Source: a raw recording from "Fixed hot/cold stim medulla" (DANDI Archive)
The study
The authors image live larval zebrafish by two-photon microscopy while the water flowing past them is warmed and cooled, and ask how neurons of the medulla represent hot and cold.

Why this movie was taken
It is one of many; optical planes through the hindbrain were recorded one after another, each during its own run of the same temperature sequence. Nobody chose it for what it shows, so it may be uneventful. Fish 90, 5 days old, nac -/-; Elavl3-H2B:GCaMP6s; plane index 6, aimed at the medulla, possibly with neighbouring regions. Each small spot is a neuronal nucleus, brighter when its neuron is active. One grey panel, 0-1068 s, 171 frames, each a 6.3 s average, so faster changes are blurred. Pixels 0.893 µm; light smoothing, fixed contrast, no motion or bleaching correction; speckle is photon noise, the focal plane may drift, and orientation may be rotated or mirrored. Approximate water temperature: about 25 °C at the start; 18 by 77 s; 25 by 102 s; 31 by 158 s; 29 by 195 s; 33-34 at 216-226 s; 32 by 320 s; 18 at 413-497 s; 25 at 542-626 s; 32 at 660-734 s; 26 by 806 s; 18 at 922-971 s; 29 at 1007-1023 s; 25 by 1051 s; 30 at the end.

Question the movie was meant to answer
Does the fluorescence of nuclei in this plane change with water temperature, and if so where and when?

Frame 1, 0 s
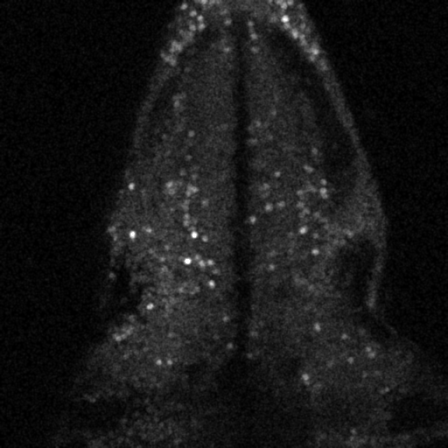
The hindbrain of a five-day-old larva is being sampled in one optical plane, with the medulla's two halves separated by the dark midline. The narrowing end probably leads toward the spinal cord, though orientation is uncertain. Each spot is a neuronal nucleus carrying H2B:GCaMP6s, which brightens when spiking raises calcium and the rise spreads into the nucleus. Nuclear signals build and decay over seconds, so they report sustained firing better than brief bursts. The even haze between spots is probably a mix of dim nuclei, out-of-focus light and neuropil that lacks label.

In other larval zebrafish work, trigeminal and other somatosensory neurons pass water temperature to the hindbrain, where some cells follow heating, others cooling, and some the rate of change. The 18-34 °C sequence will test whether neurons here do so, and whether they track level or change.

At about 25 °C, before the first cooling, most neurons sit near a low baseline. A few nuclei are strikingly bright, mostly in one half of the mid-medulla, with fainter rows running lengthwise on both sides and a dense group along the edges of the narrow end. These may be tonically active or simply express more indicator; one frame cannot tell, nor does it show any temperature response.

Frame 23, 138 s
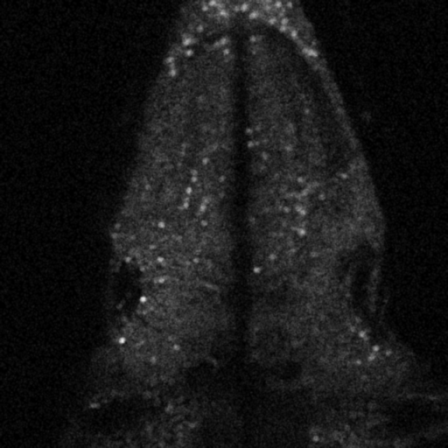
Cold recruits neurons at the lateral edges of the wider part of the hindbrain, in both halves. Nuclei beside the dark gaps climb from about 50 s as the water falls, peak at 75-88 s around its 18 °C minimum at roughly twice their level at 113 s, and are back near baseline by 101-107 s as the water returns to 25 °C. The plane shifts slightly with the cooling, but a separate run one plane away in this fish shows the same bilateral rise, so calcium probably explains most of it. One cold episode cannot separate cold level from cooling rate, or from arousal or movement.

Lengthwise rows in both medullary columns also brighten at 75-88 s, as the water turns from cooling to warming. One row fades last, and one of its nuclei is still bright at 113 s. Temperature reversal, cold itself or a brief arousal could drive them.

By 138 s the water is only back at about 25 °C, after a dip to 24 °C, so warmth has not yet been tested.

The initial bright nuclei vanished by 13 s along with a change in tissue outline, so their loss probably reflects drift, not silencing.

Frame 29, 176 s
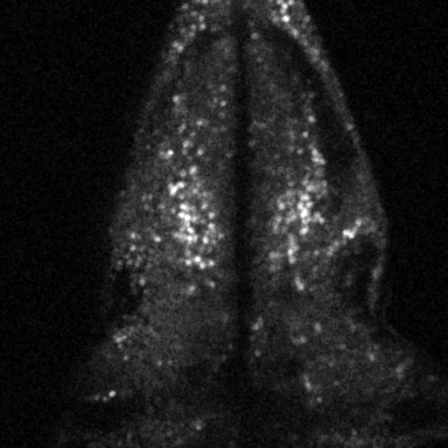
Warming recruits neurons in lengthwise columns on both sides of the mid-medulla. A few of these nuclei brighten from 144-157 s, as the water climbs from about 25 °C toward 31 °C. More join by 163 s while the surrounding landmarks still match, so this early rise is probably calcium.

Both columns then become dense and bright by 176 s, although the water has passed its peak and is cooling slightly. Slow nuclear calcium, accumulated heat drive or recurrent excitation could explain the lag. Warmth-evoked arousal or swimming drive is another possibility, since the tissue smears lengthwise at 170 s, probably because the fish moved, just before the columns fill. From 170 s, however, the lateral dark space widens and the narrow end changes shape, so a focal shift, perhaps itself thermal, probably brings in some of the added nuclei.

Lateral nuclei near one dark gap also brighten by 163 s. They lie more toward the narrow end than the neurons that lit up in the cold, and their pattern does not match, so they are probably a different, warm-recruited set. The band beside the opposite gap appears only with the shift.

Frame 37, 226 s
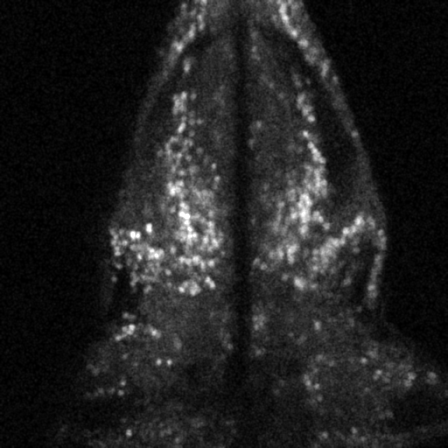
Strong heating now recruits neurons broadly on both sides of the hindbrain. While the water eased to about 29 °C, many column nuclei dimmed by 195-207 s, but a core chain in each half stayed bright, suggesting graded or slowly decaying drive. Between 207 and 220 s, as the water reached 33-34 °C, the columns filled in and lengthened, and the bands beside both lateral gaps lit up together, with weaker recruitment in the wider region. The core chains and gap outlines still match, so calcium probably explains most of this, although a small focal shift and a lengthwise smear at 226 s, probably movement, make some added nuclei uncertain.

This second rise follows heat with much less lag than the first, perhaps because the heating is faster and hotter or the circuit was still active. Such breadth could also reflect arousal or swimming drive, since this heat is probably aversive.

The lateral bands that light up in heat are mostly not the neurons that lit up in cold. They lie about 25 µm nearer the narrow end beside each gap, and the two patterns hardly correspond, so heat and cold seem to be carried by neighbouring populations with limited overlap.

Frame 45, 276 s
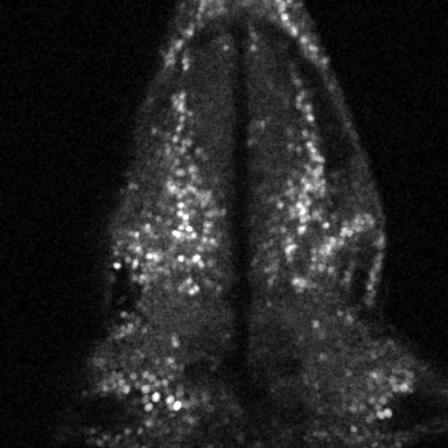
Neurons in both medullary columns stay active through the sustained warmth: their core chains remain bright to 276 s, though the water has only eased from its 33-34 °C peak and is still near 32 °C at 320 s. This favours a component that follows heat level, or slow recurrent or arousal-related activity, over a purely rate-driven response. Many surrounding nuclei fade, however. The lateral band in one half peaks around 226-232 s and is dimmer by 245-258 s, whereas the opposite band persists more evenly. Heat onset therefore probably drives a partly adapting response on top of a sustained one, although focus also changes.

In the wider region, large round nuclei join late on both sides. They climb from about 239 s and reach two to three times their earlier brightness by 276 s, just after the whole plane smears lengthwise at 258-264 s, probably because the fish moved. A separate run one plane away in this fish shows the same rise late in the heat. Slow recruitment by sustained heat, or arousal with movement, is therefore more likely than focus alone, although nearby dark spaces and the narrow end change outline and a cluster beside the midline disappears.

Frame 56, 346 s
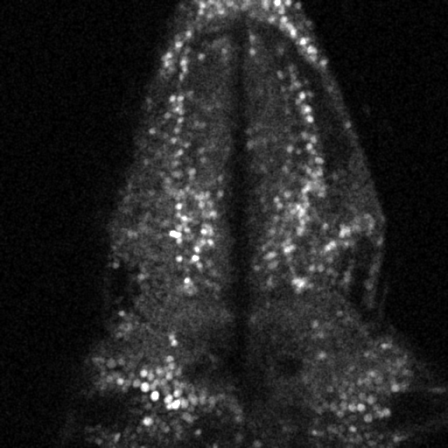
Neurons in the medullary columns keep firing through the warm plateau and into the start of cooling. Their core chains stay recognisable and bright from 276 to 346 s, which strengthens the case for sustained heat-related drive. Slow calcium decay or persistent circuit activity could still carry them past the heat itself.

Lateral neurons are less persistent. In one half, nuclei beside the dark gap fade gradually after 276 s and are mostly dim by 333-346 s, while the opposite band weakens less. Adaptation, then withdrawal of heat, would fit.

The large round nuclei in the wider region fade by 302-314 s, so their first response was transient although the water stayed near 32 °C. They rise again from about 320-327 s, just as cooling begins, and are bright and numerous on both sides by 333-346 s. The same nuclei step up together in the same places, so calcium explains this better than focus, although the narrow end fills with nuclei at the same time. The water is still 28-30 °C, so falling temperature or relief from heat is a likelier drive than cold; arousal remains possible.

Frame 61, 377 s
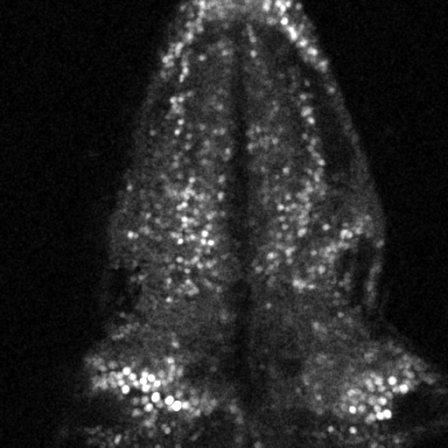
Falling temperature keeps recruiting a compact population of large-nucleus neurons in the wider region on both sides. As the water drops steadily from about 29 to 24 °C, individual nuclei in both groups roughly double in brightness between 339 and 377 s. One half was brighter at first and the other climbs in parallel. Their arrangement is kept while neighbours light up around them, so calcium is the better explanation. The rise begins well before the water is coldest, so falling temperature or relief from heat could drive it, as could arousal.

The medullary columns lose part of their heat-related drive: several of their brightest nuclei hold until 364 s, then dim, and the opposite chain thins. However, different nuclei sharpen nearby and small ones appear beside the midline at 371-377 s, so a focal shift probably contributes, and these newcomers are not clear cold responders.

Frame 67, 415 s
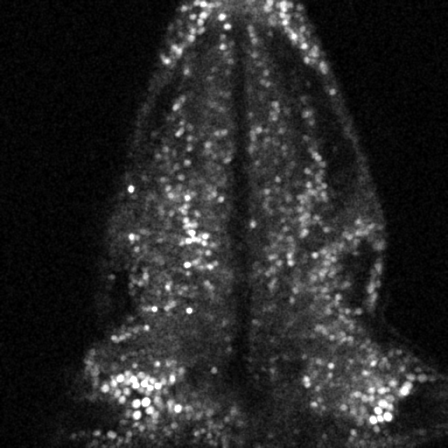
The large-nucleus neurons of the wider region stay strongly active on both sides as the water reaches about 18 °C. Their rise ends at about 383-390 s, while the water is still falling, and they then hold near that level to 415 s. Some of these nuclei exceed the display range, so a further change could be hidden.

Neurons beside both gaps now respond as well. From about 377 to 415 s they brighten steadily, by about a third in each half, in the zone that lit up in the first cold episode. Cold therefore probably recruits this lateral group again, below roughly 24 °C, although the narrow end also resolves into different nuclei from 402 s, so drift changes which cells are seen.

In the medullary columns, heat-related activity does not simply decline. Chains on both sides brighten again at 383 s, then many nuclei fade by 396-402 s, while a compact core in one half stays bright. That brief rise may be late activity or a small focal shift.

One nucleus between a column and the large-nucleus group goes from faint to very bright between 396 and 408-415 s, a strong single-cell response to cold or a chance burst.

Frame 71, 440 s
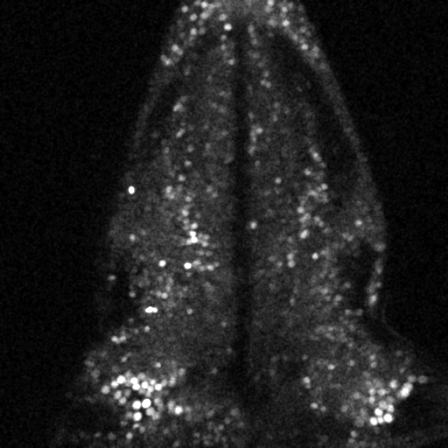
With the water now held near 18 °C, neurons here separate into fading and sustained groups. The band of neurons beside the gap in one half dims stepwise, most clearly from 427 to 440 s, and scattered nuclei in both medullary columns fade too. The gap outline and neighbouring nuclei keep their places, so calcium probably fell. Cells driven by falling temperature, or adapting to cold, would fade this way once cooling stops; settling arousal or slow focal drift could also contribute. The cluster beside the opposite gap holds its level, as neurons following cold itself would.

The large-nucleus neurons are still bright on both sides but have begun to decline from about 421 s; in one half individual nuclei are about a quarter dimmer by 440 s. That the fall begins once cooling ends suggests falling temperature drives them, or that they adapt. Compact core chains persist in both columns, so their firing is not tied to warmth alone.

A few medullary nuclei differ: the single nucleus that had flared in late cooling fades stepwise from 421 to 440 s, while a pair near the opposite gap brightens by 433 s.

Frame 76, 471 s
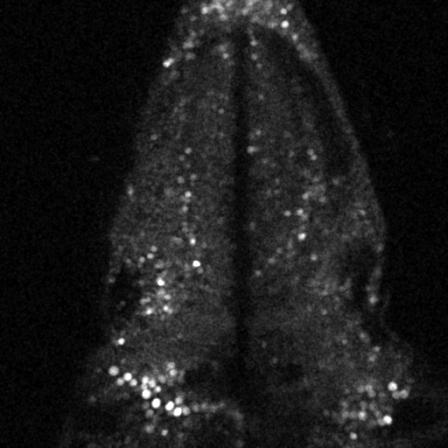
Neurons across most of the plane wind down together while the water stays near 18 °C. Both medullary columns thin to a few nuclei, and the large-nucleus groups lose about a quarter of their signal between 440 and 471 s, the opposite group most visibly. Activity that accompanied cooling is therefore not held up by cold alone; adaptation, the end of the falling temperature or settling arousal would all fit.

The plane also moves slowly through the tissue. The narrow end turns from distinct nuclei into haze, dark spaces in the wider region become clearer, and a curved row of nuclei appears along one of them, so individual losses are uncertain. A separate run one plane away shows the columns and large-nucleus groups declining at the same time, however, which focus alone would not predict.

The exception is the cluster beside one gap. It brightens by 446 s, while nearby landmarks still match, and stays bright, so these neurons probably do follow cold level, though drift may reveal some of them.

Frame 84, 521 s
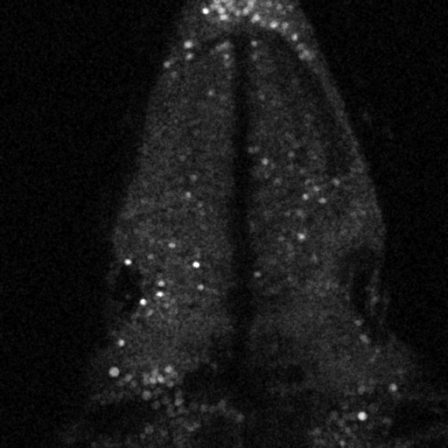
The large-nucleus neurons of the wider region go on losing activity on both sides, and most of the loss comes before rewarming. They lose nearly half of their remaining signal between 471 and 496 s, while the water is still near 18 °C, and fade further to 521 s at a similar proportional pace. Many remain recognisable as faint nuclei in the same places, so falling calcium explains this better than drift. Adaptation, or the end of the falling temperature that recruited them, fits better than release from cold, unless the true water timing differs.

The cluster beside one gap behaves differently. It holds steady through the plateau to about 509 s, then drops by 521 s, soon after the water begins to warm from about 497 s. That is what neurons sustained by cold should do. Individual cells differ: two nuclei at that gap's edge brighten by 490-496 s and stay bright, as does one in the opposite large-nucleus group, while a bright column nucleus barely changes.

Both columns thin further, with no broad rewarming response yet. The narrow end again resolves into distinct nuclei, so a focal shift probably contributes to these smaller changes.

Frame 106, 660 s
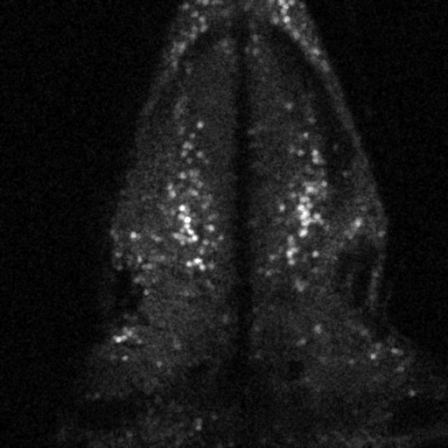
Reheating recruits both medullary columns again, now for a third time. Through the 25 °C plateau only sparse, dim chains remain, holding nearly the same pattern from 591 to 635 s. Their brightest nuclei then about double by 660 s, as the water reaches about 32 °C, and dense bright groups fill both columns. Neurons beside both lateral gaps and a cluster below one gap brighten too. This repeatability favours a heat-linked response, though arousal or swimming drive could also recur with heat. The narrow end opens at the midline and a steady bright nucleus beside the midline disappears by 660 s, so a thermal focal shift probably adds some cells.

Rewarming from cold to 25 °C gives no clear population response in the columns. Sparse chains do appear on both sides at 534-547 s, but the columns as a whole do not brighten, and the plane shifts over the same frames, then shifts back by about 584 s. A few cells may respond to rising temperature, but focus could account for them.

The cold-associated neurons lose their remaining activity: gap-edge nuclei are mostly gone by 547 s, and the large nuclei reach baseline at about the same time.

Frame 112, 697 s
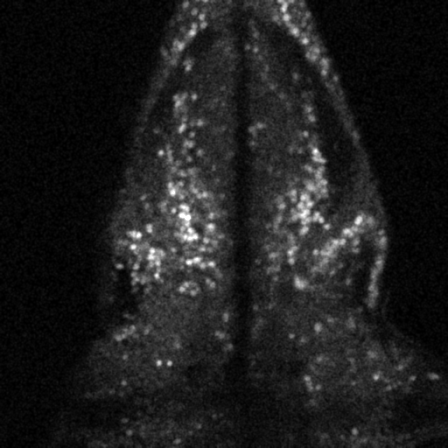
With the water held near 32 °C, neurons on both sides of the medulla keep being recruited even though heating has stopped, so their activity cannot simply follow the rate of warming. The core chain in each column stays bright and largely keeps its arrangement from 660 to 697 s, while dimmer nuclei around it brighten stepwise and the columns lengthen toward the narrow end, noticeably by 678 s. The lateral bands rise steadily in parallel throughout, and are about 1.6 times as bright by 697 s. This staggered spread suggests neurons with a higher threshold or slower integration joining an already active core. Slow nuclear calcium or building arousal and swimming drive could produce the same lag.

The cluster below one gap goes the other way, fading by 697 s, perhaps by adaptation. Nuclei also appear along the midline and scattered cells in the wider region change, so slow focal drift probably adds some newcomers, especially late. The matching core and gap outlines still make calcium the better explanation for most of the column and lateral rise.

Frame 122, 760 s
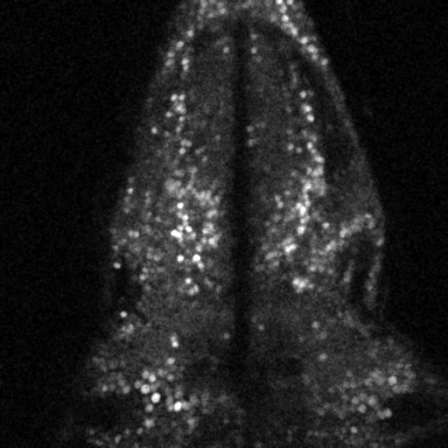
Falling temperature appears to recruit the large-nucleus neurons of the wider region again, on top of a slow rise that began in sustained heat. Both groups creep up from about 704-735 s, while the water is still near 32 °C, as they did late in the first heat. Once cooling starts they rise faster: round nuclei in one half, visible but dim at 741-748 s, brighten sharply by 760 s in the same places, and the opposite group rises too. The water is still near 30 °C, so these cells probably respond to prolonged heat and then to cooling or relief from heat, not to cold. Arousal remains possible. Slow drift, seen as a nuclear pair vanishing by 729 s and the opposite gap's outline changing, probably brought some into the plane, but it explains the late jump less well.

The lateral band in one half dims from about 716 s, before cooling starts, which suggests adaptation, though drift may contribute. The opposite band holds until about 741 s and weakens only as the water cools. Both columns keep bright core chains to 760 s, and some neighbours thin only at the end. Heat-related firing or slow nuclear calcium therefore outlasts the plateau, overlapping the cooling response.

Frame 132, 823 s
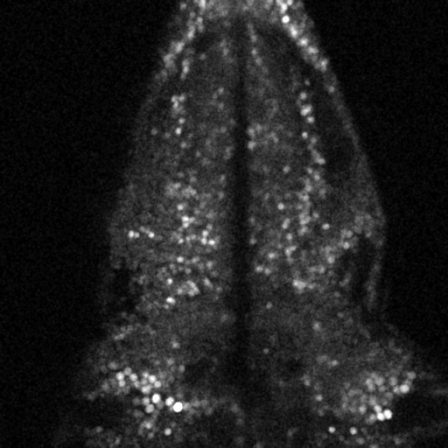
Continued cooling now drives the large-nucleus neurons on both sides. Both groups climb from 760 to 792 s, before the water has even fallen to 26 °C; in one half many dim nuclei become bright, and a pair at its edge is bright by 823 s. In the other half, the brightest nuclei keep their places while more join laterally. This repeats the first large cooling at intermediate temperatures, so falling temperature or relief from heat remains the better trigger than cold. The groups hold to 823 s although cooling slows sharply after 806 s; slow nuclear calcium could carry them that long.

The medullary columns keep their core chains until about 804 s, then lose brightness by 823 s, as expected if heat drive and slow nuclear calcium are running down. The whole plane smears lengthwise at 779 s and recovers by 792 s, probably because the fish moved, so arousal or swimming may contribute.

Gap-edge nuclei vanish by 804 s, small nuclei appear beside the midline and the narrow end changes shape by 810-823 s. Similar midline cells appeared in the first large cooling, suggesting a repeatable thermal focal shift that adds to the column loss and lateral newcomers.

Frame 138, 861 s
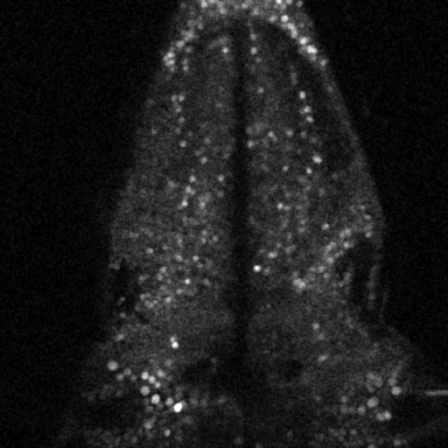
Neurons in both medullary columns fire again briefly as the water drifts slowly through about 25 °C. Both chains are dimming until 836 s, then their brightest nuclei rise together by about a quarter at 842 s, stay up at 848 s and fade by 861 s, an abrupt rise and slower decay that suits a short burst read through slow nuclear calcium. A similar brightening came at 383 s, but in faster, colder cooling, so temperature alone does not predict it. A swim or arousal could cause both, although a small focal shift could add to it: some cells differ at 842 s and the narrow end fills in afterwards.

A nuclear pair between one column and the large-nucleus group, bright earlier in this cooling at 773-792 s, dims by 836 s and brightens again stepwise from 842 s without moving, so calcium probably rose. A nucleus beside the midline rises as its neighbours dim.

Large-nucleus neurons lose about half of their signal on both sides between 829 and 861 s, while a bright core persists. Cooling had slowed to a small fraction of its earlier rate from 806 s, so these cells probably need fast cooling to stay active, or they adapt; drift may contribute.

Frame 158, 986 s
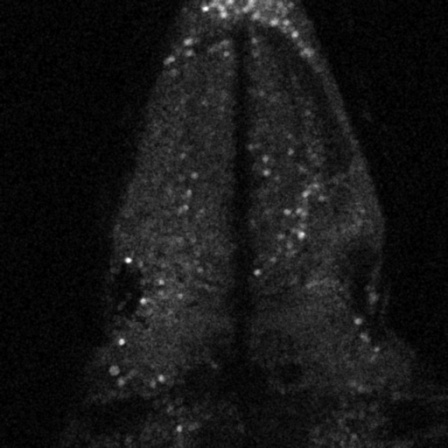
Cold probably sustains a group of neurons beside one lateral gap, and recruits its counterpart more briefly. As the water falls toward 18 °C, nuclei in one half brighten by 880-905 s and the opposite cluster condenses by 905-924 s. The first cluster holds to 967 s, then drops sharply by 986 s as rewarming starts; the opposite one fades from about 936-942 s, still in steady cold. The same contrast was seen in the previous cold plateau, and the lit cells resemble those of the first cold episode.

The large-nucleus neurons weaken by 905 s, recover slightly on both sides at 924-942 s after cooling resumes, then fall through the plateau and are mostly gone by 986 s. In both cold plateaus this fall begins before the water warms, which favours a response to falling temperature, or adaptation, over release from cold. New nuclei between these groups at 905-942 s suggest drift, and the altered narrow end and gap at 986 s make part of the final loss uncertain.

A few gap-edge nuclei remain bright, as in the previous rewarming. One column thins, while a slanting chain in the other persists. The nuclear pair that had brightened again fades by 911-924 s in the same place, so its response was probably transient.

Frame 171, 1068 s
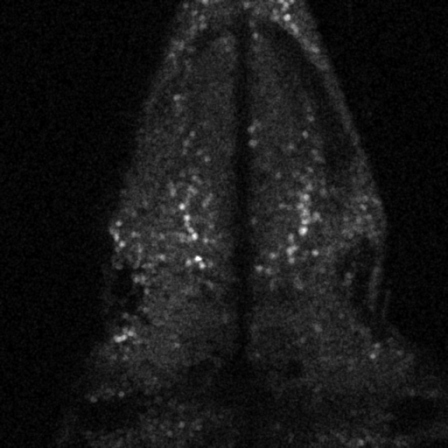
Rapid rewarming recruits both medullary columns again, now below the temperature of the earlier strong heat: they are sparse at 999 s, fill together by 1011 s near 29 °C and peak at about 1018 s, with the lateral nuclei in one half and the cluster below that gap. Rising temperature, or warmth just above 28 °C, probably drives them, though arousal could too. The response is much weaker than at 31-34 °C. During the dip toward 25 °C, one column dims but keeps its chain, while the other thins by 1043-1055 s. As the water climbs to 30 °C, both become bright by 1068 s, along with the same one-sided lateral nuclei and cluster; the opposite lateral band does not clearly join.

The chains at 1068 s resemble those at 1011-1018 s more than those at 1043-1055 s, and the narrow end differs too. The plane may therefore shift with temperature, exaggerating both the loss and the return.

The large-nucleus neurons stay quiet during the dip. This weakens my idea that falling temperature alone drives them; stronger prior heat or a longer fall may be needed, unless they are out of focus.

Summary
In other larval zebrafish work, somatosensory neurons carry water temperature to hindbrain cells. Here, H2B:GCaMP6s reports slow, sustained activity in such cells. Heat repeatedly recruits neurons in a lengthwise column in each half of the medulla: they rise from 144-176 s, broaden at 207-220 s near 33-34 °C, fill again at 660-697 s and more weakly at 1011 and 1068 s, near 29-30 °C. Core chains persist through the plateaus and into cooling. Lateral bands join in strong heat; one fades sooner, probably by adaptation.

Cold recruits a mostly separate lateral group beside the gaps at 75-88, 383-421 and 905-942 s. On one side it lasts until the water warms; on the other it fades during steady cold.

Large-nucleus neurons in the wider region rise late in sustained heat (239-276 s, 704-735 s), then more strongly as the water cools from heat (320-390 s, 741-829 s). They decline from about 421 s, well before rewarming at 497 s, and again when cooling slows after 806 s. They are therefore not cold-level cells. The focal plane shifts throughout, partly with temperature, and exaggerates many of these changes.

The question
Yes, for populations, in three places. In the columns and lateral bands, heat brings back closely matching patterns at 226-239 and 697-710 s. Column activity lags heat and seems to combine level with warming rate. The lateral cold pattern of 75-88 s returns at 917-942 s, and hardly matches the heat pattern. The large-nucleus response repeats in both long coolings from heat, is only weak in the first cooling from 25 °C, and is absent in the 1023-1051 s dip. A separate run one plane away in this fish shows all three at corresponding times, so focus alone cannot explain them. Rewarming from cold to 25 °C gives no clear column response. Arousal and swimming remain unseparated: the tissue smears at 170, 226, 258-264 and 779 s, probably with movement, during or just after heat. I cannot assign tuning to most single cells.

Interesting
1. Large-nucleus neurons respond to prolonged heat and then to cooling from it, decay in steady cold, and stay quiet in the 1023-1051 s dip. They may signal relief from heat, or integrate a long fall in temperature. Confidence is moderate for the time course, low for the cause. Varying prior heat and cooling rate, with a second, calcium-insensitive nuclear marker, would test this.

2. Lateral cold neurons differ across the midline: one side follows cold to its end, the other adapts within about 30 s. This could be a true asymmetry, or a tilted plane sampling different sustained and adapting cells on each side. Confidence is moderate for the difference, which recurs in two plateaus, and low for its cause. Volumetric imaging of both sides would settle it.

3. At constant warmth (660-697 s), activity spreads from the core chains to dimmer neighbours and lateral bands. This could reflect different thresholds, slow integration or recurrent excitation. Confidence is moderate for the spread, low for its cause. Heat steps of different size and length, then silencing of core cells, would distinguish these. Brief column bursts at 383 and 842 s, at different temperatures and cooling rates, may instead mark swims; tail recording would show.

